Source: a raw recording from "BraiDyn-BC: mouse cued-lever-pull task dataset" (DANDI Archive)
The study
Wide-field calcium imaging of mouse dorsal cortex was combined with behavioural measurements over 15 sessions of learning to pull a lever for water, to ask how cortex-wide activity relates to movement and learning. The same mice were also imaged at rest and, after training, under anaesthesia during sensory stimulation.

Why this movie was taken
It is one of many recordings, from a sensory-stimulation session, and was not chosen for what it shows. Head-fixed, anaesthetised male mouse VG1-GC#124 (VGluT1-Cre::Ai162, 124 days old); GCaMP6s in excitatory neurons, imaged through the intact skull, reports population activity, not single cells. Left panel: blue-excited fluorescence, fixed contrast. Right panel: blue minus violet dF/F (reduces blood-flow signals; some remain on vessels), against each pixel's 25th percentile in this clip, -4.9% (black) to +18.5% (white). Olfactory bulbs at top, visual cortex at bottom, left hemisphere on the left; the picture may be rotated or mirrored. Excerpt of 199 frames, 0 to 59.4 s, about 0.3 s apart, each averaging 9 raw frames; motion-corrected by the authors, no bleaching correction stated. Spatial scale not recorded. Stimuli: right whisker pad 3.8-4.8 and 31.9-32.9 s; flashing light to left eye 12.1-13.1 and 42.7-43.7 s; white noise 21.6-22.6 and 51.4-52.4 s.

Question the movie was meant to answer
Does cortical activity change around each type of stimulus, and if so where and when, compared with activity at other times?

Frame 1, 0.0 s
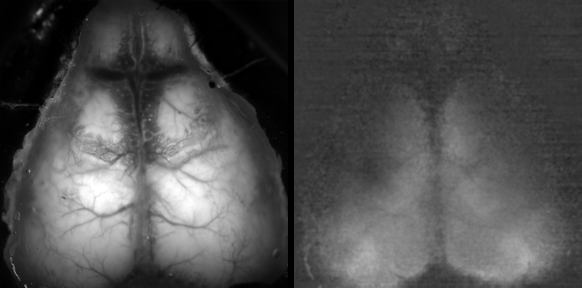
The excitatory neurons of the dorsal cortex form a sheet across both hemispheres, with frontal motor areas behind the olfactory bulbs, somatosensory areas further back and to the side, retrosplenial cortex along the midline, and visual cortex at the rear. Spiking and the accompanying depolarisation let calcium in, and GCaMP6s reports this as a slow population signal that outlasts the firing by hundreds of milliseconds or more. Thalamic input drives each sensory area, and callosal and other long-range axons link the areas.

The experiment tests whether that routing survives anaesthesia. From known crossed pathways, right whisker input should reach left barrel cortex, and left-eye flashes mainly right visual cortex. Noise should engage auditory cortex, which lies at the lateral edge and may be poorly seen.

No stimulus has yet been given in this clip, but the cortex is not silent. Calcium is above the low reference level over much of both hemispheres, highest in two nearly mirror-image posterolateral patches, probably in or beside visual cortex, and weaker in left lateral, probably somatosensory, cortex. This bilateral pattern fits spontaneous activity coordinated across the callosum or by shared subcortical drive, as in anaesthetic slow waves. One frame cannot show a wave, however, and uncorrected bleaching could raise early values.

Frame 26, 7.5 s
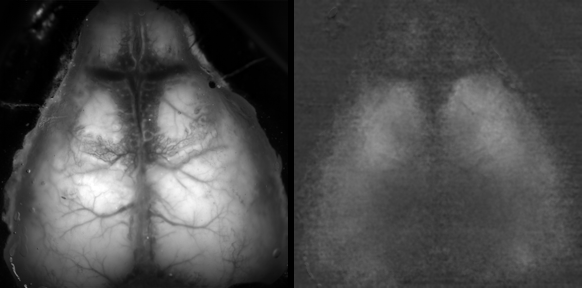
The cortex is cycling between active and quiet states on its own, which supports anaesthetic slow waves and means bleaching cannot explain the early pattern. Calcium drops across both hemispheres by 1.5 s, except in left visual cortex, which is already rising. Nearly all of both hemispheres joins by 2.1 s; posterior populations then fall silent while frontal motor and anterolateral, probably somatosensory, populations keep rising to a peak at about 3.6 s. This up state has therefore travelled from back to front. It was building before whisker input began at 3.8 s, so the stimulus did not cause it.

The rest of the cortex rejoins from 4.2 s, activity peaks at 5.1 s and falls close to reference by 6.0 s. Posterior cortex on both sides then re-ignites first, at 6.3 s, the whole cortex is active by 6.9 s, and frontal and lateral areas outlast the rest at 7.5 s. Recurrent and long-range excitation probably carries this second back-to-front sweep, and adaptation probably ends it behind the front.

From 4.8 s, while and after the whiskers are stimulated, a left lateral patch stands above its right counterpart, 9.7% against 6.8% at 5.1 s, and the excess lasts to about 6.0 s. Its crossed position fits barrel cortex, but the up state passing through confounds it; the second whisker trial is the test.

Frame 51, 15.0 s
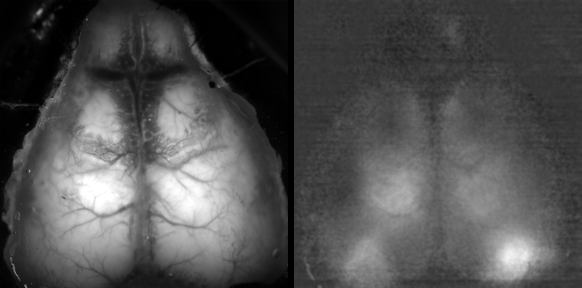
Right visual cortex is now responding to the left-eye flash, as crossed retino-thalamic input predicts. Before it, the slow cycle continues: both hemispheres fall quiet by 8.7 s, near-global activity in which visual cortex takes little part peaks at 9.6 s, and a deep trough follows at 11.4 s. Activity restarts along the midline on both sides by 11.7 s, before the light, so the broad rise around flash onset is an up state that was already due.

Within about half a second of onset, however, right posterior cortex climbs without its partner: at 12.9 s right visual cortex is 5.8% above reference and left visual cortex 2.2% below. The rest of the cortex falls silent by 13.5 s, while right visual cortex keeps rising and reaches the display ceiling by 14.4 s, well after the light has ended. Stray flash light cannot explain this. The left focus starts only at about 13.2 s, roughly 0.9 s after the right, so callosal or other spreading recruitment is more likely than equal direct drive to both sides.

From 14.1 s a new up state joins the visual foci, and by 15.0 s medial parietal or trunk–hindlimb areas are strong, more on the left. Recurrent firing, this up state and slow GCaMP6s decay probably prolong the right focus. Bilateral patches also occurred without stimulation at 0 s, but those were equal on the two sides; the 10-point right excess here is what points to the flash.

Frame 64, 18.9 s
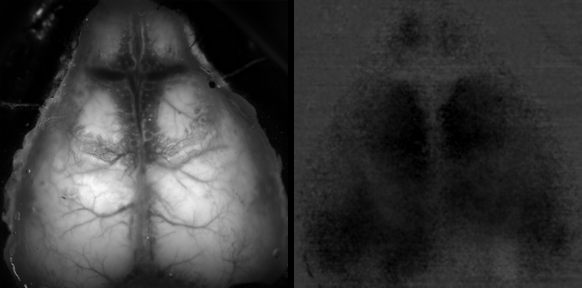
With no stimulus present, the cortex runs through a full spontaneous cycle, showing that its largest-scale events need no sensory input. The visual response fades first: by 15.6 s the right focus has weakened to about the level of its left counterpart, and by 16.2 s only small remnants persist there and in left medial parietal or trunk–hindlimb cortex.

By 16.8 s excitatory populations across both hemispheres are active almost uniformly, while the olfactory bulbs do not join. This is probably an up state synchronised by recurrent, callosal and thalamocortical excitation. A faint medial rise at 16.2 s may mark its start, but sampling is too coarse to show direction. Visual cortex does not stand out in it, so the post-flash focus was not simply this kind of global event.

Activity collapses by 17.7 s, frontal areas quieten before the most posterior cortex at 18.3 s, and a deep trough follows at 18.9 s. This probably reflects a down state caused by adaptation currents and lost recurrent drive, although residual blood-flow signal could deepen it.

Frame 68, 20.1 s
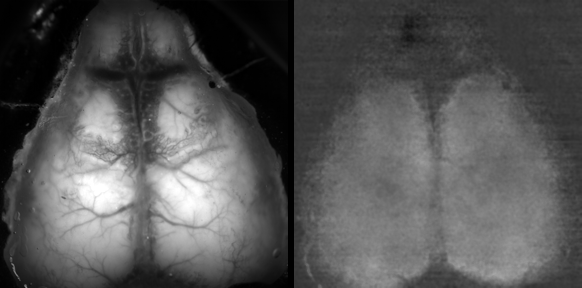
The cortex leaves its down state without a stimulus and enters another near-global up state, about 3 s after the last one peaked. Down-state silence deepens slightly in frontal motor areas at 19.2 s, while faint patches appear in posterior cortex on both sides. At 19.5 s calcium rises first in posterior, probably visual, cortex and in a medial strip, strongest on the left, while frontal and lateral populations are still low. By 19.8 s nearly all of both hemispheres has joined, and by 20.1 s calcium is higher and almost even, with a small left lateral area lagging. The olfactory bulbs stay out.

This order fits the faint medial start at 16.2 s and the posterior starts before it. Recovered posterior and medial neurons probably fire first and recruit the rest through recurrent, callosal and thalamocortical excitation, though 0.3 s sampling cannot trace the route. In other anaesthetised mice, visual-to-motor propagation is one of a few recurring slow-wave motifs [PMC5401891].

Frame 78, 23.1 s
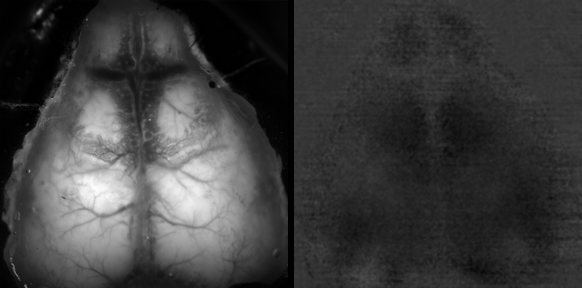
White noise has not visibly evoked a response of its own; the cortex runs another spontaneous slow cycle through it. Excitatory activity collapses by 20.7 s, and by 21.0 s two mirror-image posterolateral patches, probably in or beside visual cortex, are already rising before the noise, while medial frontal motor areas keep sinking to 21.3 s. By 21.6 s, about noise onset, the patches are strong and the activity reaches toward the midline, probably into retrosplenial cortex, while frontal and lateral areas stay low. By 22.2 s most of both hemispheres has joined, so this up state clearly builds from back to front, probably through recurrent and long-range excitation.

Noise could have hastened that recruitment, but no lateral auditory focus appears. Activity fades by 22.5 s, with the noise still on, and a down state, milder than the one at 19.2 s, follows at 23.1 s.

The two visual foci rise together and nearly equally here. The right one outlasts the left by only about 1 percentage point, against 10 after the flash, so a spontaneous posterior start of this kind does not reproduce the flash response.

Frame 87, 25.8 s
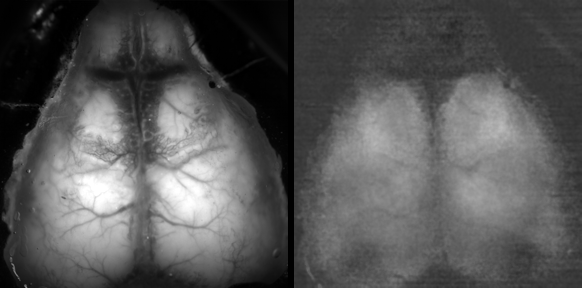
With no stimulus present, the cortex fits two near-global up states into this interval, the peaks seen only about 1.8 s apart. Excitatory populations recover from the deep trough at 23.4 s, faintly in lateral and right medial parietal cortex, and by 24.0 s both hemispheres are active. Calcium falls by 24.6 s but less deeply than at 23.1 s, with anterolateral, probably somatosensory, populations staying slightly raised. Activity returns at 25.2 s and is stronger at 25.8 s, mainly in anterolateral areas and right medial parietal or trunk–hindlimb cortex. The shallower trough probably left neurons less hyperpolarised, and so quicker to re-ignite through recurrent and thalamocortical excitation.

Posterolateral, probably visual, patches stay low on both sides in both events, although similar areas led the up state at 21.6 s. They may still be adapted from that firing, though residual blood-flow signal could also darken them. Leadership thus shifts from cycle to cycle, so isolated post-stimulus foci need repeat trials.

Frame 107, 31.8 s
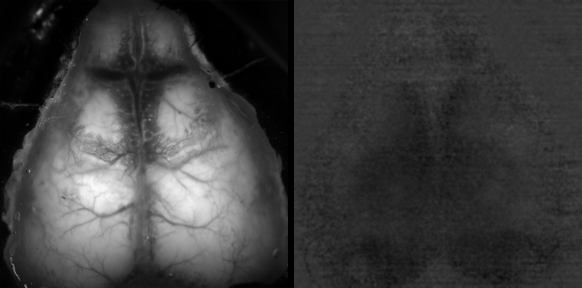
The cortex keeps cycling without a stimulus and falls into a down state just before the second whisker stimulus. Up-state activity fades by 26.7 s, lasting longest in anterolateral, probably somatosensory, populations on both sides, and most of both hemispheres is active again by 27.6 s, starting from posterior cortex.

As that event fades, two nearly mirror-image posterolateral, probably visual, patches grow from 28.2 s and are strongly active by 28.8 s, with a weaker medial strip, while frontal and lateral populations are low. By 29.1 s the activity has spread forward, and it peaks across both hemispheres at 29.4 s. Posterior medial cortex is then the first to fall silent, by 30.0 s, so activity and silence both sweep from back to front, as recurrent recruitment followed by local adaptation would predict. These strong patches match on the two sides, about 11% each at 28.8 s, so they lack the right bias that followed the left-eye flash.

A further, nearly even event peaks at 30.9 s and collapses by 31.8 s. This low baseline helps the whisker test, but a spontaneous up state may be due, so early left barrel activity would be the telling sign.

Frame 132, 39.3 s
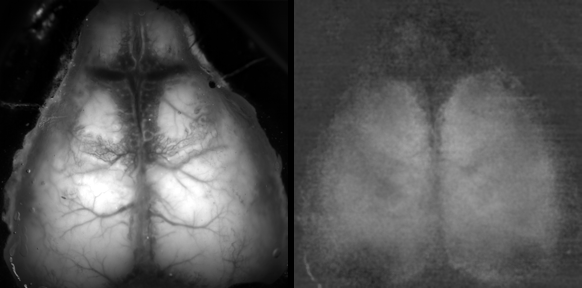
The second whisker trial repeats the left barrel-cortex excess, so a crossed whisker response is now likely. At 32.1 s, within about half a second of stimulus onset, left lateral cortex rises while its right counterpart is still falling. The left leads by about 2 percentage points at 32.4 s and 2.8 at 33.0 s (6.8% against 4.0%), and the sides even out by 33.9 s. The patch lies where one appeared at 5.1 s, and the excess is about as large. A near-global up state peaks around it at 32.7 s, starting in frontal and lateral rather than posterior cortex. Whisker input may have triggered it through the thalamus, though a spontaneous one was due.

Central, probably trunk–hindlimb or parietal, populations take less part on both sides. After a dip at 33.6 s, a separate, weaker up state starts in posterior cortex at 33.9 s and involves frontal cortex by 34.5 s, while the central low is deeper on the right.

Quiet returns at 35.7 s. Posteromedial cortex starts another up state at 36.0 s, most of both hemispheres joins by 36.3 s, and anterolateral activity lingers to 37.2 s. A very deep trough follows at 38.1 s, perhaps deepened by residual blood-flow signal. By 39.3 s nearly all dorsal cortex is active again, from a posteromedial start, including the central areas, so their earlier low was temporary.

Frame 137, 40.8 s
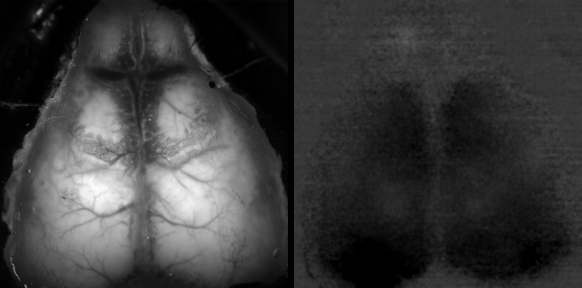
The up state ends without a stimulus, and excitatory populations fall silent in a staggered order. Posterior, probably visual, cortex, already the weakest participant at 39.3 s, drops further by 39.6 s, while activity elsewhere holds and is strongest in right parietal and lateral somatosensory cortex. The rest fades steeply by 39.9 s, reaches about reference by 40.2 s and keeps falling until 40.8 s, with frontal motor and posterior areas lowest. Adaptation currents and loss of recurrent drive probably end the firing, while slow GCaMP6s decay stretches the apparent decline and residual blood-flow signal may deepen the posterior low.

Two small mirror-image patches, probably trunk–hindlimb or medial parietal cortex, fall least and stand out at 40.5 s. The left one lies about where calcium was slightly lower at 39.3 s, so these neurons may fire later or simply swing less between states.

A weak focus in the left olfactory bulb outlasts the cortical up state, suggesting separate local activity, though it is near noise.

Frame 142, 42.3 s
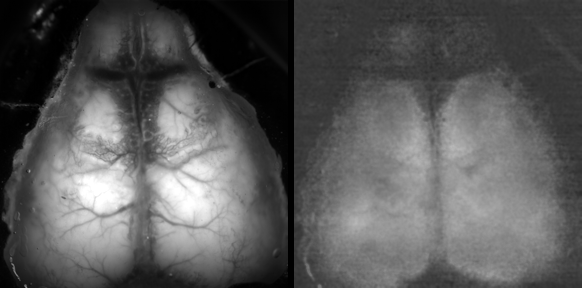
The cortex climbs from its down state into another near-global up state before the second flash, which starts at 42.7 s, so this rise cannot be a visual response. Silence first deepens to 41.1 s, most in medial frontal motor and posterior areas. By 41.4 s posteromedial populations, probably retrosplenial and medial visual, recover on both sides while frontal motor and right lateral cortex stay low. By 41.7 s activity runs forward along the midline, and by 42.0 s frontal and lateral areas have joined. This is the clearest back-to-front, medial-to-lateral recruitment so far, probably carried by recurrent and long-range excitation.

The left posterior area that fell furthest joins late, perhaps because it was more hyperpolarised. By 42.3 s activity is nearly even, slightly higher in medial motor and left posterolateral cortex. The flash will therefore meet an active, perhaps soon refractory cortex, making a right visual response harder to isolate.

The left bulb focus flickers between samples, so I withdraw it as separate activity.

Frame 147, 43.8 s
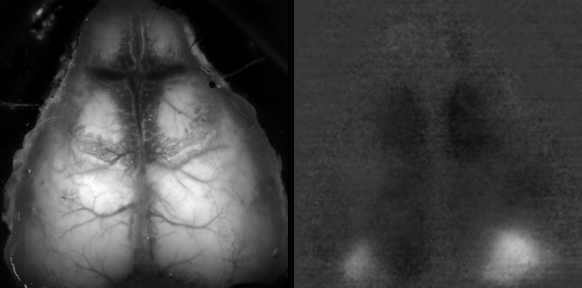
Right visual cortex answers the second left-eye flash while the rest of the dorsal cortex shuts down. Excitatory populations on both sides are still active at 42.6 s, as the light comes on, with the two visual areas nearly equal. Calcium fades elsewhere by 42.9 s, but right visual cortex holds and then climbs to 10% by 43.2 s and 11% by 43.8 s, as frontal motor areas fall into a trough. Left visual cortex also stands out against the silence, yet its calcium falls from 8% to 4% over the same second, so it is fading more slowly than its surroundings rather than clearly responding.

A right focus growing against a global decline, within about half a second of onset and on the crossed side in both trials, makes a retino-thalamic response very likely. Right visual cortex exceeds left by 7 points at 43.8 s; outside the flashes its lead has so far stayed below 4. Two trials are still few.

Thalamic drive probably overcomes local adaptation, while surrounding cortex, just out of its up state, is too refractory to be recruited. The lack of an early left rise argues against strong uncrossed input or light reaching the other eye, and leaves callosal relay as a possible later route; in other rodents callosal input alone was not enough to drive visual cortex without its own thalamus [PMC7171107].

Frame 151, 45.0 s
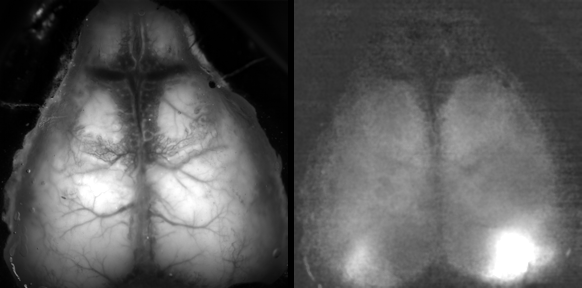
Right visual cortex keeps gaining activity after the flash ends at 43.7 s, and a new up state spreads across the cortex around it. At 44.1 s frontal motor populations sink to their lowest while both posterolateral foci strengthen. By 44.4 s calcium rises around both foci and along the posterior midline, with frontal and right lateral cortex still low. By 44.7 s nearly all of both hemispheres has joined, and frontal activity grows further by 45.0 s as left posteromedial cortex begins to fade.

The visual response may have triggered this back-to-front recruitment once neighbouring neurons recovered, but similar sequences ran without light, and one was due.

Left visual cortex joins only now, tripling from 4% at 43.8 s to about 12% by 44.7 s, more than a second after the right responded. It therefore behaves like cortex recruited by the up state or by callosal relay rather than like a direct target of the flash. The right focus stays about 6 points higher, and by 44.7 s it reaches the display ceiling, so its true lead is larger. Its continued growth probably combines recurrent firing or a light-off response with up-state input and slow GCaMP6s kinetics.

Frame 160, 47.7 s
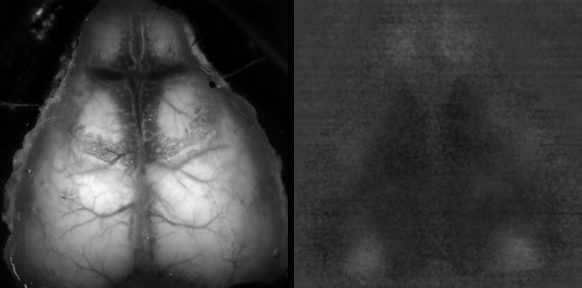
The visual response is winding down, while visual cortex on both sides takes part in one more spontaneous cycle. By 45.6 s the right focus has fallen from its peak, and posteromedial, probably retrosplenial and medial visual, cortex is silent while frontal and lateral populations stay active. By 45.9 s only the two posterolateral foci stand out, right above left. Slow GCaMP6s decay from a high level contributes, but some firing probably persists.

At 46.2 s, 2.5 s after the light ended, the left focus has regrown to nearly match the right and posteromedial cortex is rising again. Near-global activity at 46.8 s, including a small right medial parietal focus, again fits back-to-front recruitment. Loss of the asymmetry suggests that intrinsic excitability, not the flash, drives this event. Activity collapses by 47.4 s into a deep trough at 47.7 s, with weak foci remaining.

Both olfactory bulbs are slightly raised from 45.9 s and remain so in this trough, so they do not follow the cortex; local bulb activity or residual blood-flow signal could explain it.

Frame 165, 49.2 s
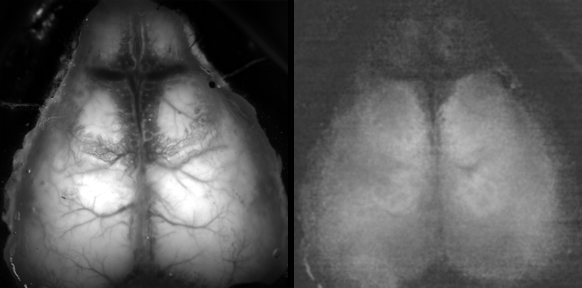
The cortex leaves its trough without a stimulus, and this time left visual cortex leads. Silence deepens in frontal motor and central areas by 48.0 s, while the left posterolateral focus strengthens and the right one weakens. By 48.3 s the left focus is larger, and activity has spread through posteromedial cortex on both sides and faintly forward along the midline. Nearly all of both hemispheres has joined by 48.6 s, again fitting back-to-front recruitment. By 49.2 s activity is strongest in medial motor and mirror-image trunk–hindlimb or medial parietal populations, as posteromedial cortex fades, so the active peak has probably moved forward as the early-firing neurons adapt.

Right visual cortex may lag because its flash-driven firing left it more adapted. This left lead, about 5 percentage points, shows that visual asymmetry can also arise spontaneously, but it is roughly half the right lead after each flash and on the opposite side, so it does not account for the crossed flash response.

The bulb signal fades by 48.0 s and returns weakly with the up state, so I no longer read it as sustained, independent activity.

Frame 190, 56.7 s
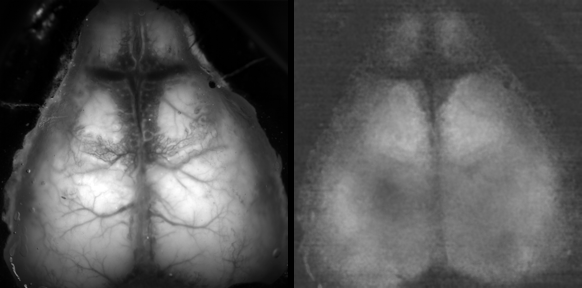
White noise again evokes no distinct auditory response, and the cortex keeps cycling around it. At 50.1 s excitatory populations in both posterolateral, probably visual, areas are strongly active alone; medial motor activity follows by 50.4 s, and the whole cortex by 50.7 s. Just after noise onset, at 51.6 s, calcium is low across most cortex, leaving a left visual focus and weak anterolateral activity on both sides. During the noise the left visual focus grows, activity spreads through posteromedial cortex by 51.9 s, and a near-global up state peaks at 52.2 s. This is the usual posterior start, and the left focus was raised beforehand. Noise could still have hastened it, since sound can evoke bursts in mouse visual cortex under deep isoflurane [PMC3504086], but no lateral auditory focus appears.

Anterolateral populations then strengthen to 53.1 s. Visual and medial motor areas are active together at 54.3 s, fade by 55.2 s and give way to broad activity at 55.8 and 56.7 s. Left parietal and right posterolateral cortex lag then, perhaps from local adaptation.

The strong visual foci here match on the two sides or favour the left, unlike the right-biased flash response. Left lateral cortex, however, exceeds the right by about 2.5 percentage points at 52.8 and 55.5 s without whisker input, nearly as much as after whisker stimulation, so that response is less secure than the visual one.

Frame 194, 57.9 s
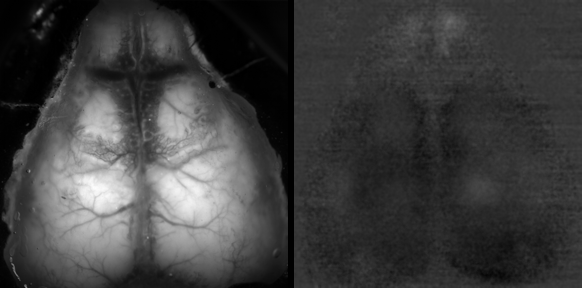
The up state ends without a stimulus, and excitatory populations across the dorsal cortex fall silent together over about a second. Calcium declines smoothly from 57.0 s. Frontal motor and left lateral populations hold out longest, still slightly raised at 57.3 s, before nearly all of the cortex drops below reference by 57.9 s, deepest in right posterior, probably visual, cortex. Adaptation and lost recurrent drive probably stop the firing, with GCaMP6s decay smoothing the fall. Left parietal cortex never catches up, so it was a weak or early-ending participant rather than the late one I suggested.

A small right medial parietal or trunk–hindlimb focus stands out at 57.9 s. These neurons may be starting to recover first, but one sample cannot show that.

Both olfactory bulbs, active with the cortex at 56.7 s, lose about half their signal but stay some 2% above reference when the cortex is below it. This suggests partly independent bulb activity, perhaps from mitral and tufted cells, although residual blood-flow signal remains possible.

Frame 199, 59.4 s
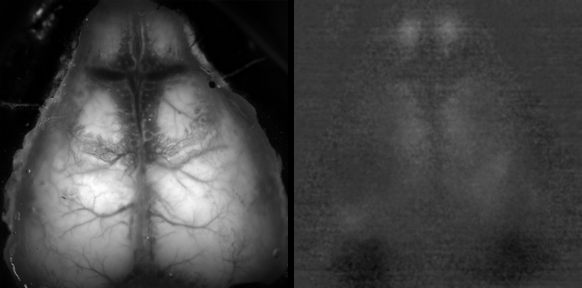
The cortex completes one more unstimulated up state, which begins in parietal cortex. The right medial parietal or trunk–hindlimb focus strengthens at 58.2 s with a weaker mirror-image partner, so these neurons were indeed recovering first. Most of both hemispheres has joined by 58.5 s, probably through recurrent, callosal and thalamocortical excitation. By 58.8 s frontal activity has grown, and at 59.1 s medial motor populations outlast the rest, before a collapse to near reference by 59.4 s.

Two posterolateral, probably visual, areas participate least and end lowest, perhaps still adapted or hyperpolarised, although residual blood-flow signal could deepen them. Posterior cortex has started most up states in this clip, so it is the usual starting site but not the only one.

Both olfactory bulbs stay raised throughout, about 3–4% on each side, which strengthens the case for partly independent bulb activity.

Over the whole clip, spontaneous cycling dominates the signal. Against it, left-eye flashes drive right visual cortex in both trials and right whisker stimulation is followed by a left lateral excess in both, the first clear and the second likely; noise shows no response of its own.

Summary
Excitatory neurons across the anaesthetised dorsal cortex alternate between shared activity and near-silence, as in slow waves, and GCaMP6s reports this with a lag. In one minute 27 up states pass, with peaks typically about 2 s apart. Recurrent, callosal and thalamocortical excitation probably recruits each one; adaptation and lost recurrent drive probably end it. The deepest troughs are at 11.4, 38.1 and 41.1 s. Most up states start in visual or retrosplenial cortex and reach frontal and anterolateral areas later (6.3-7.5, 21.0-22.2, 28.5-29.4, 41.4-42.0, 48.0-48.6 s), but the one at 58.2 s starts in parietal cortex. Mirror-image visual areas join some up states strongly and others weakly, and can stay raised when the rest is quiet (47.7 s) or end lowest (59.4 s). On this background, right visual cortex rises far above left after both left-eye flashes, and left lateral cortex, probably barrel cortex, rises above right after both right-whisker stimuli.

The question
Flash: yes. Right visual cortex starts to exceed left within about half a second of onset, keeps growing after the light ends, and leads by 10.7 and at least 9.1 percentage points (14.4 and 45.6 s); outside these periods its lead never passes 3.6. Spontaneous posterior foci are equal or favour the left (28.8, 48.3, 50.4 s). Whisker: likely. Left lateral cortex leads by about 3 points at 5.1 s and 2.8 at 33.0 s, in the same place, but leads of 2.5 occur without stimulation (52.8, 55.5 s). In three further recordings, one of this mouse and two of another, the same left area gained on the right after all six whisker trials (mean 3.1 points), and right visual cortex gained on left over six flashes (mean 2.9, but none in one trial); random onsets almost never gave such means. Noise: no distinct auditory focus at 21.6-22.5 or 51.6-52.8 s; both times an up state led by visual cortex was under way, and auditory cortex may be poorly seen. Evoked activity is local and one-sided, while spontaneous activity is widespread and mostly symmetric. Many-trial averages sorted by cortical state would measure its size.

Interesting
First, 23 of 27 up states begin in visual or retrosplenial cortex, and anterolateral cortex is usually last. Other anaesthetised mice show a visual-to-motor wave among a few recurring motifs, commoner as anaesthesia lightens [PMC5401891]. One of the four exceptions is the up state during the second whisker stimulus, which starts in frontal and lateral cortex, so sensory input might move the starting site. Confidence is good for the usual order, low for the whisker effect. Faster imaging at several anaesthetic depths, with stimuli timed to down states, would test it.

Second, a 1 s flash leaves right visual cortex ahead for about 3 s, while left visual cortex begins to rise only 0.9-1.4 s later. Recurrent firing or a light-off response could sustain the right; callosal relay or the next up state could recruit the left. I am fairly sure of the timing in these two trials, less of the cause. Varying flash duration, and silencing right visual cortex or the callosum, would test it.

Third, the olfactory bulbs drift upward over the minute, from about 0 in the first 25 s to 2-3% after 45 s, follow the cortical cycle only weakly, and stay raised while the cortex falls quiet (57.9-59.4 s). Mitral and tufted cells may follow local or breathing-related input. Confidence is low, because blood-flow signal may remain; recording respiration, blocking the nostrils and imaging a calcium-insensitive fluorophore would help.

